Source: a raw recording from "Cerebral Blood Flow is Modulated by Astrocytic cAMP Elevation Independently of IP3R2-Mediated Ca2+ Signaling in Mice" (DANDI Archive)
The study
Astrocytes wrap the brain's blood vessels. The authors ask whether raising astrocytic cAMP with bPAC, a blue-light-driven enzyme expressed by AAV, changes vessel diameter in mouse cortex, and whether this needs calcium release through IP3R2.

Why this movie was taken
It is one of many recordings and belongs to the control group compared with bPAC mice. Awake female, 12 weeks; the metadata list the Itpr2(tm1Kmik) strain, but this animal's genotype is unclear. Somatosensory cortex is seen from above by one-photon macroscope. Albumin-mScarlet labels blood plasma, so surface vessels are bright. Left: fluorescence. Right: smoothed change from the first 14 s, black -5% to white +5%, mid-grey none. Bright lines along both walls mean widening, dark lines narrowing; one bright and one dark wall means movement. Blue light 14.2 to 15.2 s; its camera leak can dim all vessels. The clip is an excerpt, 0 to 89.4 s, 0.6 s per frame (3 raw frames averaged). Small sideways shifts were corrected and broad brightness changes divided out; slow, even vessel brightening can be background bleaching. Scale not recorded; the view may be rotated or mirrored.

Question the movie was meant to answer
In a control mouse, do the surface vessels change in width or brightness around the blue-light pulse, and if so where and when?

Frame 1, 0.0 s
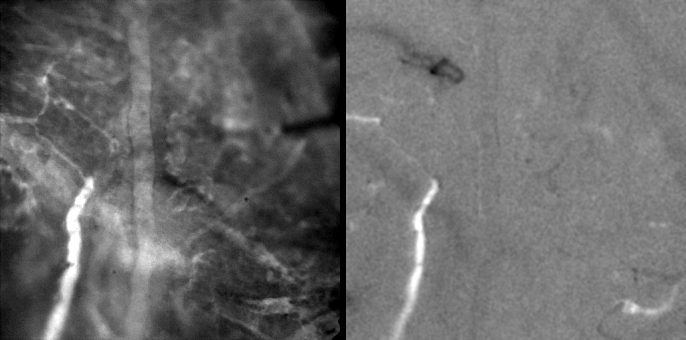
The cortex's surface vessels are carrying albumin-mScarlet plasma before any blue light. Arterioles set their calibre through smooth muscle, which integrates pressure, neuronal and endothelial signals, and arousal; venules drain blood more passively. Astrocyte endfeet wrap vessels within the brain and may tune this tone. In bPAC mice, blue light would raise astrocytic cAMP; this control asks what the vessels do when light arrives without that drive, in an awake animal whose tone can drift spontaneously.

A broad, straight trunk crosses the field amid finer branches, some possibly in the overlying meninges; its form alone does not say whether it is an artery or a vein. Its calibre sits close to its pre-light average, with only faint, opposed wall lines that suggest slight displacement. The very bright vessel beside it differs: its whole lumen exceeds the 14 s average, so it holds more labelled plasma now than it will on average before the pulse. Because the signal fills the lumen rather than outlining both walls, I read this as local plasma content, perhaps a sluggish segment with few red cells, more than dilation, although widening of a blurred vessel could contribute. Short bright segments and one darker patch elsewhere show that such fluctuations are local, not a shared change in tone.

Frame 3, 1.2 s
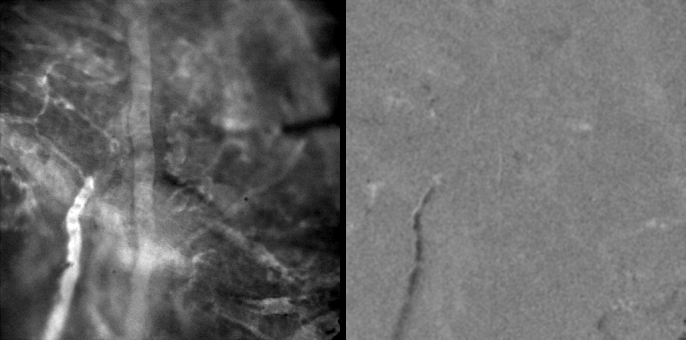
The brightest vessel loses its excess of labelled plasma within about a second, well before the blue light. Its lumen, far above the pre-light average, is only slightly above it at 0.6 s, then falls below along its core by 1.2 s. Red cells exclude albumin-mScarlet, so a cell-rich stretch of blood probably replaced a plasma-rich one. Arteriolar muscle usually takes longer to change calibre, and the loss follows the core rather than two matching walls, so constriction is less likely. A brief focus or tissue shift in this awake mouse could contribute. Such a rapid swing weakens my earlier suggestion of a sluggish segment, as does the dip below average against simple bleaching.

The trunk probably moved rather than changed width: its faint wall lines switch, with one wall brightening alone at 0.6 s and nearly fading by 1.2 s. The short bright segments and the dark patch also largely return to average, so I see no sustained, shared change in tone.

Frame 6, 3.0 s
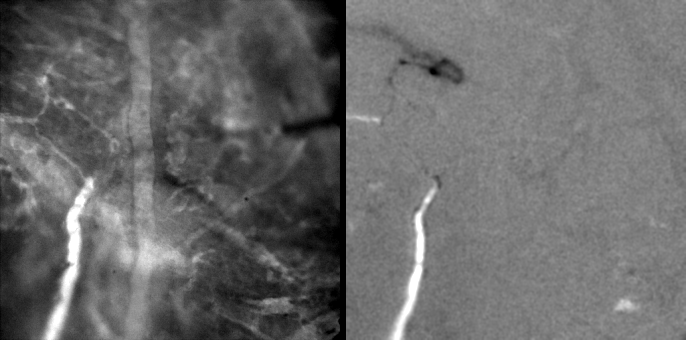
The brightest vessel swings from plasma-poor back to plasma-rich within about a second, still more than 11 s before the blue light. Its lumen darkens further until 1.8 s. By 2.4 s the dip is fading and the end farthest from the fine branches is brightening first, and by 3.0 s nearly the whole lumen is far above average while the tip at the branches stays dark. That order suggests plasma-rich blood entering from the far end and moving toward the branches, although two frames cannot prove flow direction.

At 3.0 s a separate vessel and the patch at its end abruptly dim, along with some fine branches, while a short segment beside them brightens. Opposite signs in neighbouring vessels, with the trunk almost unchanged, make a whole-field focus shift less likely than I allowed earlier. Red cells and plasma probably divide unevenly at branch points, so haematocrit fluctuates from branch to branch. With the lumen filled rather than the walls outlined, I still see no clear dilation.

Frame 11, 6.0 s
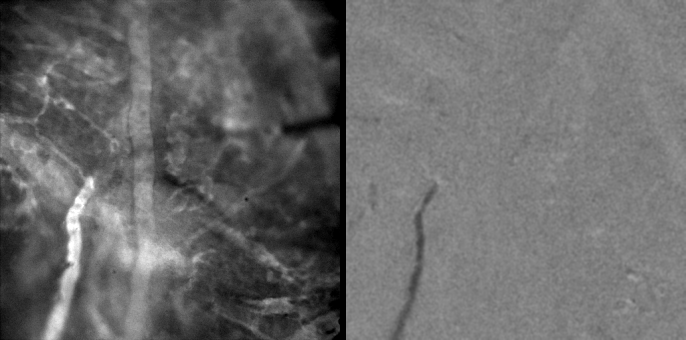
The brightest vessel clears its plasma-rich blood in about a second, then settles into a cell-richer state, still more than 8 s before the blue light. At 3.6 s its albumin-mScarlet signal has fallen most at the end farthest from the branches, while the branch end is still rich. The far end also brightened first, so the plug's arrival and departure both fit flow toward the branches. The lumen reaches about average by 4.2 s, then dims modestly along its core through 6.0 s. Because bright bursts raise the pre-light average, this dimness may be close to the vessel's usual state rather than constriction.

The dimmed vessel and its patch, and the short bright segment, also return to near average by 4.2 s. This shared ending would fit vessels linked at a junction, where plasma-rich and cell-rich blood arrive by different branches; a brief common flow or pressure disturbance could also contribute. The surrounding tissue stays in place over these seconds, which argues against movement as the cause. The trunk shows no sustained paired wall lines, so its calibre appears stable.

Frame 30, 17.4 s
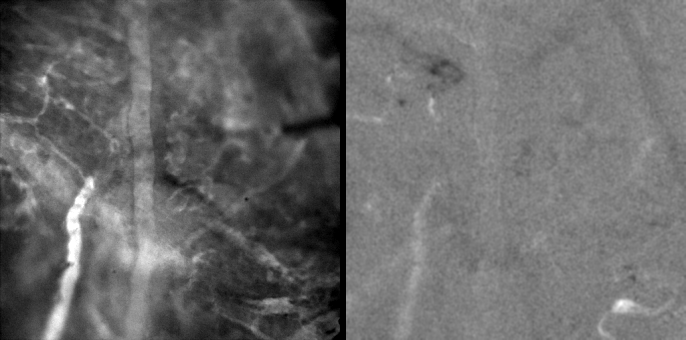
The blue light passes without a clear vessel response: by 17.4 s, about 2 s after the pulse, the vessels are still mainly redistributing cells and plasma. My earlier reading that the brightest vessel had settled was wrong: its lumen turns plasma-rich at 7.8 s, poor at 10.2 s, rich again from 11.4 s, first at the end farthest from the branches, and near average at 13.8 s. From 15.0 to 16.8 s it is plasma-poor across most of its lumen, and by 17.4 s it is modestly rich again, the same alternation as before the light. The patch that dims at 17.4 s had turned plasma-rich at 7.8 to 9.0 s, and a distant patch with curved arms swung from rich to poor over the same second.

The broad, blurred vessels, including the one passing beneath the brightest one, carry slightly more signal at 15.6 s. This was already faintly present before the light and has mostly gone from them by 17.4 s, so a spontaneous flow, volume or focus change is more likely than a light response. The trunk keeps about a quarter of a percent more signal through 17.4 s, small enough for filling or background bleaching. Its faint wall lines at 15.0 s amount to a little over 1% in width, within its pre-light fluctuation, so its calibre appears stable, although slower responses remain possible.

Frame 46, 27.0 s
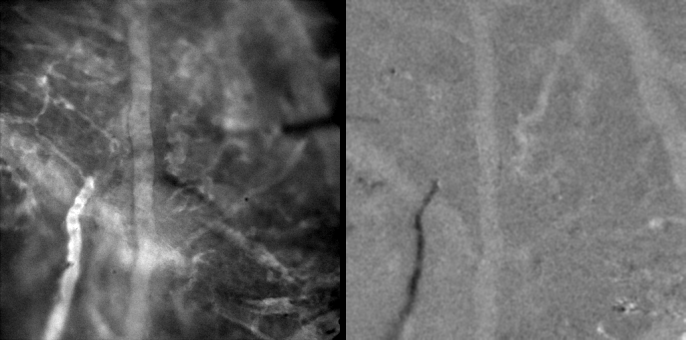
Several separate vessels now hold more labelled plasma signal together, about 12 s after the blue light. The broad corner vessel, a winding branch and the vessel beneath the brightest one had brightened faintly at 24.0 s and faded by 25.2 s; with the trunk they are clearly above average at 27.0 s. Their lumens brighten fairly evenly without stronger paired wall lines, so a modest rise in blood volume or a lower haematocrit fits better than clear widening. The reversal at 25.2 s argues against bleaching alone, but focus or brightness correction could contribute, and timing alone does not tie it to the light. Both trunk walls were faintly outlined at 18.0 s, about 3 s after the light, but a widening of 2 to 3% is no larger than the trunk's swing at 0.6 s.

The brightest vessel goes its own way: plasma-poor from 20.4 s, modestly rich at 22.8 to 23.4 s, poor at 24.6 s, rich at 25.2 s, then poor again, too fast for ordinary muscle tone. At 19.2 s plasma-rich blood filled only its far end, and at 19.8 s only a faint excess remained, now at the branch end, which again fits flow toward the branches.

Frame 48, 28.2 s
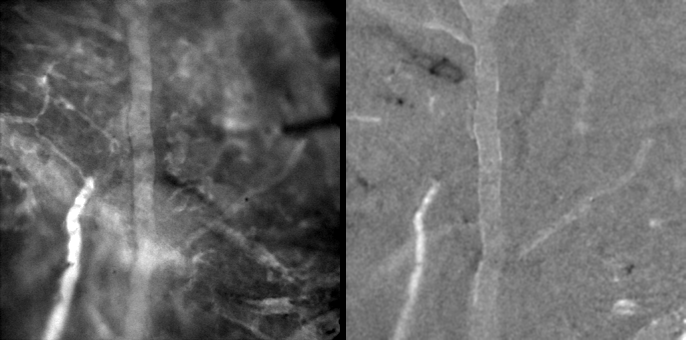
The trunk now widens clearly for the first time, about 13 s after the blue light. One wall brightens at 27.6 s, and by 28.2 s both walls are outlined along the middle stretch while the lumen stays modestly above average, a gain of about 4% in calibre. Lower down one wall line is fainter, but the calibre has grown by a similar amount there. Two walls moving apart this quickly suggest an artery whose muscle is relaxing more than a vein filling passively: in running mice, pial arteries dilate rapidly and strongly, veins more slowly and less [PMC4181491]. The trunk is therefore probably a pial artery, although a brief pressure rise could also stretch it, and nothing here reports what prompted the change.

The corner vessel and winding branch return to near average as a diagonal vessel beside the trunk and a side branch joining it brighten, so the shared rise at 27.0 s was brief. A patch near that side branch dims as the short segment brightens.

The brightest vessel refills with plasma-rich blood from its far end at 27.6 s and throughout by 28.2 s, which again favours flow toward the branches.

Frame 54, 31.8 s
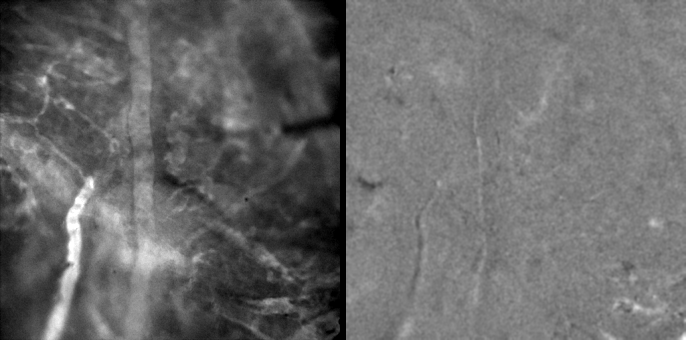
The trunk widens briefly, then returns toward its earlier calibre, the best evidence so far for a real width change. Both walls are outlined most clearly at 28.8 and 29.4 s, when the calibre is about 6 to 7% above its pre-light value, while the lumen's extra albumin-mScarlet signal is already fading, so the wall signal is not just added brightness. The pair weakens at 30.0 s and is mostly gone by 30.6 s, leaving one faint wall line and at most 2% of extra width by 31.8 s. The side branch and the diagonal vessel fade over the same seconds. Muscle that relaxes for a second or two and then regains its tone fits this short episode; a passing pressure rise remains possible. It begins some 12 s after the light, and one trial cannot separate delayed response from spontaneous variation.

The brightest vessel turns plasma-poor at 29.4 s, rich at 30.6 s after its far end rises first, and near average by 31.2 s. At 30.6 s the patch dims and a short segment brightens with it, as at 3.0 and 28.2 s. The surrounding tissue does not shift, so this recurring trio fits linked branches exchanging cell-rich and plasma-rich blood, or a common pressure disturbance, better than tissue motion.

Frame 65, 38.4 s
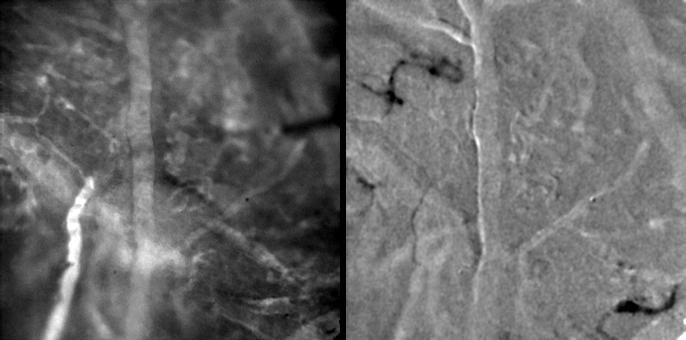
The trunk begins a second widening, about 22 s after the light, while other broad vessels hold more labelled plasma and the fine branches lose theirs. At 37.2 s both walls are faintly outlined, mainly the one away from the brightest vessel, and the calibre is already about 4% up. By 38.4 s the opposite wall is bright and the first slightly dark, yet the calibre has grown to about 5 to 7%. Nearby tissue shifts sideways for about a second at the same time, but by much less than the wall moves, so real widening and movement of the awake mouse overlap. Relaxing arterial muscle, perhaps with arousal, would fit. A fainter shared rise in plasma signal at 34.2 to 34.8 s had faded by 37.2 s without clear widening.

The patch near the side branch, which forms a small vascular loop, turns plasma-rich at 33.0 s as a neighbouring branch dims, then plasma-poor by 34.2 s while the short segment and the brightest vessel's far end turn rich. At 38.4 s dimming runs continuously through branch and loop, and a distant patch, bright until 37.2 s, also darkens. Because the signal follows connected lumens, passing cell-rich blood gains support, although brief compression remains possible.

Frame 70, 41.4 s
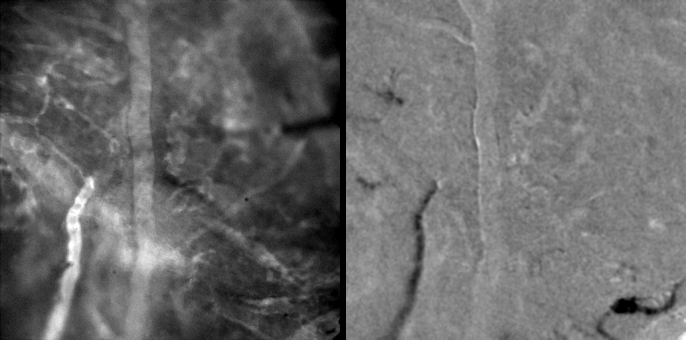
The trunk's second widening peaks about 24 s after the light and then subsides more slowly than the first. At 39.0 s both walls are outlined over a long stretch and the calibre is about 8 to 10% above its pre-light value. By 40.2 s it is down to about 5 to 6%, and by 41.4 s to about 3%, with mainly the wall nearer the brightest vessel still outlined, so a slight sideways displacement overlaps the narrowing. The side branch, diagonal vessel and broad vessels lose their extra albumin-mScarlet signal over the same seconds, while the trunk's own lumen changes little. As at 28 to 30 s, muscle that relaxes briefly and regains tone, perhaps with arousal or movement, fits better than one sustained response to light; passive stretch by a pressure rise is still possible.

The dark branch and loop largely clear by 39.6 s, as expected for a passing cell-rich stretch, while the distant patch stays dark. The brightest vessel turns plasma-poor, first along its shaft at 39.6 s and to its tip by 40.2 s, supporting flow toward the branches.

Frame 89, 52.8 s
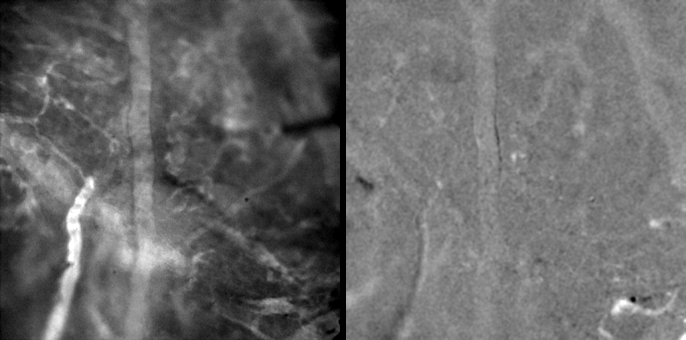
The distant patch exchanges its blood slowly, the clearest sign yet of cells and plasma moving through a vessel. It stays plasma-poor through 46.8 s, probably holding a cell-rich stretch in a nearly stalled segment. At 47.4 s one curved arm turns plasma-rich, by 48.0 s a bright front enters the near side of the patch, and by 49.2 to 49.8 s the front has filled most of it, while the other arm is still dark. Plasma-rich blood starts into that arm by about 50 s and reaches its far part by 52.8 s. This arm-to-arm order over several seconds fits directed flow, in by one arm and out by the other, and is hard to explain by focus or pressure alone. The dark branch near the trunk also clears gradually, while the loop beside it turns plasma-rich briefly at 42.6 to 43.2 s and the brightest vessel again swings independently.

The trunk shows no third widening: its wall away from the brightest vessel stays dark without a matching partner, suggesting slight displacement or at most slight narrowing. Broad vessels gain faint signal at 45.0 s and again from 49.2 s, probably fluctuating blood volume, with bleaching possible. Nothing here is tied to the light.

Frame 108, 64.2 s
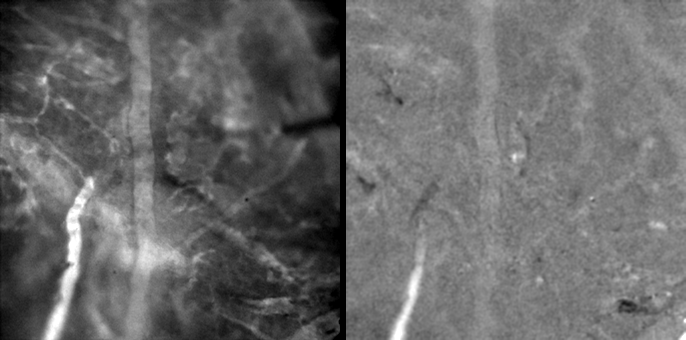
The vessels keep redistributing cells and plasma, with one more brief shared filling and no trunk widening. The trio recurs at 55.2, 58.8 and 61.8 s, some 3 to 4 s apart: the brightest vessel turns plasma-rich from its far end to its tip while the patch dims and the short segment brightens. At 58.8 s the dimming follows the branch from that patch and switches abruptly to bright in the short segment, with a faint bright branch leading to it from the brightest vessel's tip. Cell-rich and plasma-rich streams meeting at a junction would probably explain this. At 64.2 s plasma-rich blood fills only the brightest vessel's far end, again fitting flow toward the branches.

At 60.6 s the corner vessel, winding branch and the vessel beneath the brightest one gain signal together, about 45 s after the light, then mostly lose it by 62.4 s; the trunk's lumen hardly takes part. The trunk's single dark wall fades by 64.2 s without a matching partner, suggesting displacement. The distant patch no longer stalls: it turns plasma-poor at 57.0 s, rich at 58.8 s, richer at 61.8 s and poor again by 63.0 s, so its blood now exchanges within a second or two.

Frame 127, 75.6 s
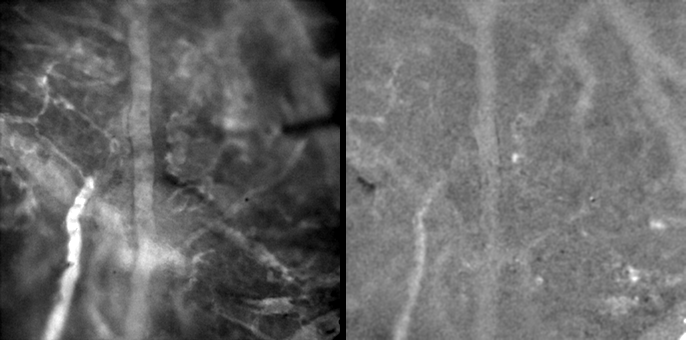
Cells and plasma keep trading places in the brightest vessel, which alternates between plasma-rich and plasma-poor with no sustained width change, about a minute after the light. The plasma-rich blood at its far end at 64.2 s reaches the tip by 64.8 s and is fading by 66.0 s, again fitting flow toward the branches. The lumen is strongly plasma-poor at 67.8 s; at 68.4 s a new plasma-rich stretch fills the far end only, and at 69.0 s it fills the tip too, fading by 69.6 s. At 72.0 and 73.8 s only a narrow core is dim, probably red cells streaming centrally rather than constriction, which should darken both walls. At 69.0 s the patch dims and the short segment brightens with it, but at 64.8 s the short segment brightens without the patch dimming, so the trio persists loosely. A vessel bridging toward the winding branch also turns plasma-rich at 64.8 to 65.4 s.

The distant patch goes from plasma-poor to rich by 68.4 s, poor by 71.4 s and modestly rich again by 75.6 s.

The trunk, corner vessel and winding branch hold more signal by 75.6 s, probably a modest filling, with bleaching contributing. The trunk's single dark wall returns without a matching partner, suggesting displacement, not clear narrowing.

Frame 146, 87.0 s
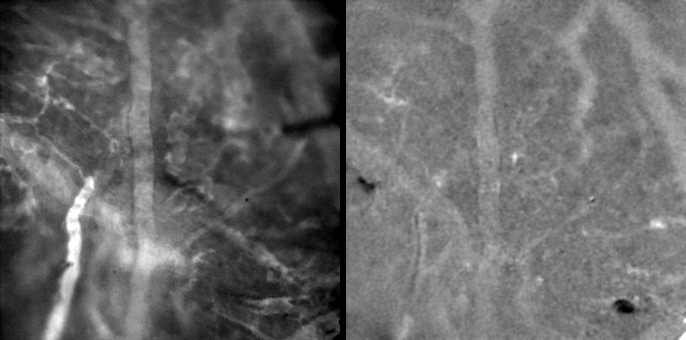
The vessels near the end of the recording behave as they did at the start, exchanging cells and plasma locally with no sustained width change, over 70 s after the light. The brightest vessel is strongly plasma-poor at 78.6 s, rich at its far end but not its branch end at 79.2 s, rich throughout at 79.8 s, and slightly poor in its core at 81.6 s. The same far-end-first filling repeats at 85.2 to 85.8 s, again fitting flow toward the branches. At 83.4 s its edges are rich around a duller core, as red cells streaming centrally would leave them; the same pattern returns by 87.0 s. The trio recurs: the patch near the side branch is dim when this vessel is rich at 79.8 and 83.4 s, with the short segment bright, and bright when its core is poor at 81.6 s.

The distant patch again shows directed flow. Cell-rich blood enters by one curved arm at 82.8 s, darkens the patch by 83.4 s and moves into the opposite arm by 84.0 to 84.6 s; plasma-rich blood follows by the same arm at 85.2 s and fills the patch at 85.8 s, and a second cell-rich stretch has darkened it by 87.0 s.

The broad vessels gain signal at 81.6 s, lose much of it by 83.4 s and regain it, suggesting fluctuating filling beyond any bleaching. The trunk's single dark wall again lacks a clear partner.

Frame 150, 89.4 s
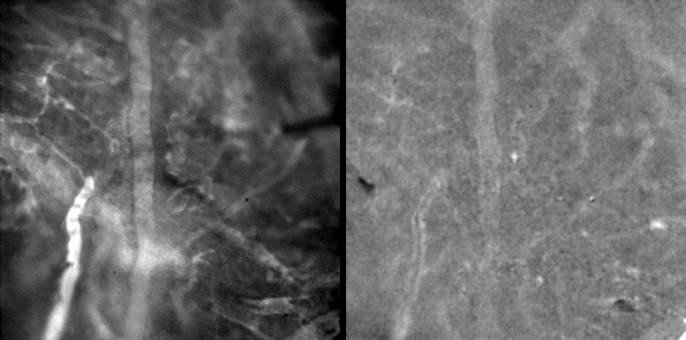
A plasma-rich stretch of blood passes through the brightest vessel within about two seconds, and the clip ends with no sustained width change. The vessel's core is cell-rich at 87.6 s, but by 88.2 s albumin-mScarlet fills the lumen, most strongly at the far end. At 88.8 s that end is fading while the branch end stays bright, again fitting flow toward the branches. By 89.4 s bright edges flank a duller core. These mimic the paired lines of widening, but they appear as the core loses plasma, so red cells streaming centrally are more likely.

The trio recurs at 88.2 s, but the patch near the side branch is partly recovered by 88.8 s while the vessel is still rich, so the link is loose. The distant patch's cell-rich blood moves into its outflow arm at 87.6 s and has left the patch by 88.2 s, with slight dimming again by 89.4 s.

The corner vessel and winding branch lose signal, which bleaching alone would not explain, while the upper trunk stays modestly bright without paired wall lines. Overall, this trial shows spontaneous fluctuations in blood content and brief trunk widening, with no clear response tied to the light.

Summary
Cortical surface vessels carry red cells and plasma in proportions that vary by vessel and moment. Arterioles set inflow through smooth-muscle tone, while venules mostly fill and drain passively. Albumin-mScarlet marks only plasma, so a lumen brightens when it holds more blood or fewer red cells. In this awake control mouse, blood content fluctuated throughout. The brightest vessel alternated between plasma-rich and plasma-poor, often within a second or two, from 0 s to 89.4 s. A distant patch also exchanged its blood arm to arm, most clearly at 47.4 to 52.8 s. The blue light at 14.2 to 15.2 s brought no distinct change. The straight trunk, probably a pial artery because both walls moved apart so quickly, widened by about 6 to 7% at 29.4 s and about 8 to 10% at 39.0 s, returning toward its earlier calibre within about 2 and 4 s. By 64.2 and 89.4 s, the trunk and several broad vessels were modestly brighter, through filling, bleaching, focus or some combination.

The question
The movie answers partly. I saw no clear change in width or brightness locked to the pulse. The faint extra signal in broad vessels at 15.6 s preceded the light and had mostly gone by 17.4 s. The trunk held about 0.25% more signal for some 5 s after it, too little to separate from filling or background bleaching. Faint paired trunk walls at 18.0 s meant only 2 to 3% widening, no more than at 0.6 s. Brightness changed locally before, during and after the light, especially in the brightest vessel. The trunk's two widenings, starting about 12 and 22 s after the light, were the only convincing width changes. In two other control recordings, one with this mouse's subject id, sharp-walled vessels widened by about 4% and 17% just after the light, at 15.6 s, so controls can respond, perhaps through arousal or movement, and this trial does not show that controls never do. One trial without a no-light comparison cannot exclude a small or delayed response, and genotype is unclear, so it says nothing about IP3R2.

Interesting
First, the brightest vessel swings in plasma content without sustained widening. Its far end leads its branch end by about 0.4 s across the recording (for example 19.2 to 19.8, 64.2 to 64.8, 79.2 to 79.8 s), so plasma-rich and cell-rich stretches probably flow toward the branches. I am fairly sure of the exchange and direction. Line scans with separately labelled red cells would test both.

Second, the brightest vessel, a looped patch near the trunk's side branch and a short segment often change together, the patch with opposite sign (3.0, 58.8, 69.0, 88.2 s). A bright link from the vessel's tip to the short segment, where the dark branch from the patch also ends, suggests two streams meeting at a junction. The tissue stayed in place, so motion is unlikely, but pressure could contribute. My confidence is moderate; vessel tracing and faster imaging would help.

Third, the trunk's two brief widenings could be relaxing arterial muscle, perhaps through arousal or movement; tissue shifted slightly during the second. In running mice, pial arteries dilate faster and more than veins [PMC4181491]. I am fairly sure of the widening, moderately of the vessel type and unsure of the cause. Simultaneous pupil, locomotion and arteriole-diameter recordings, with no-light trials, would test it.

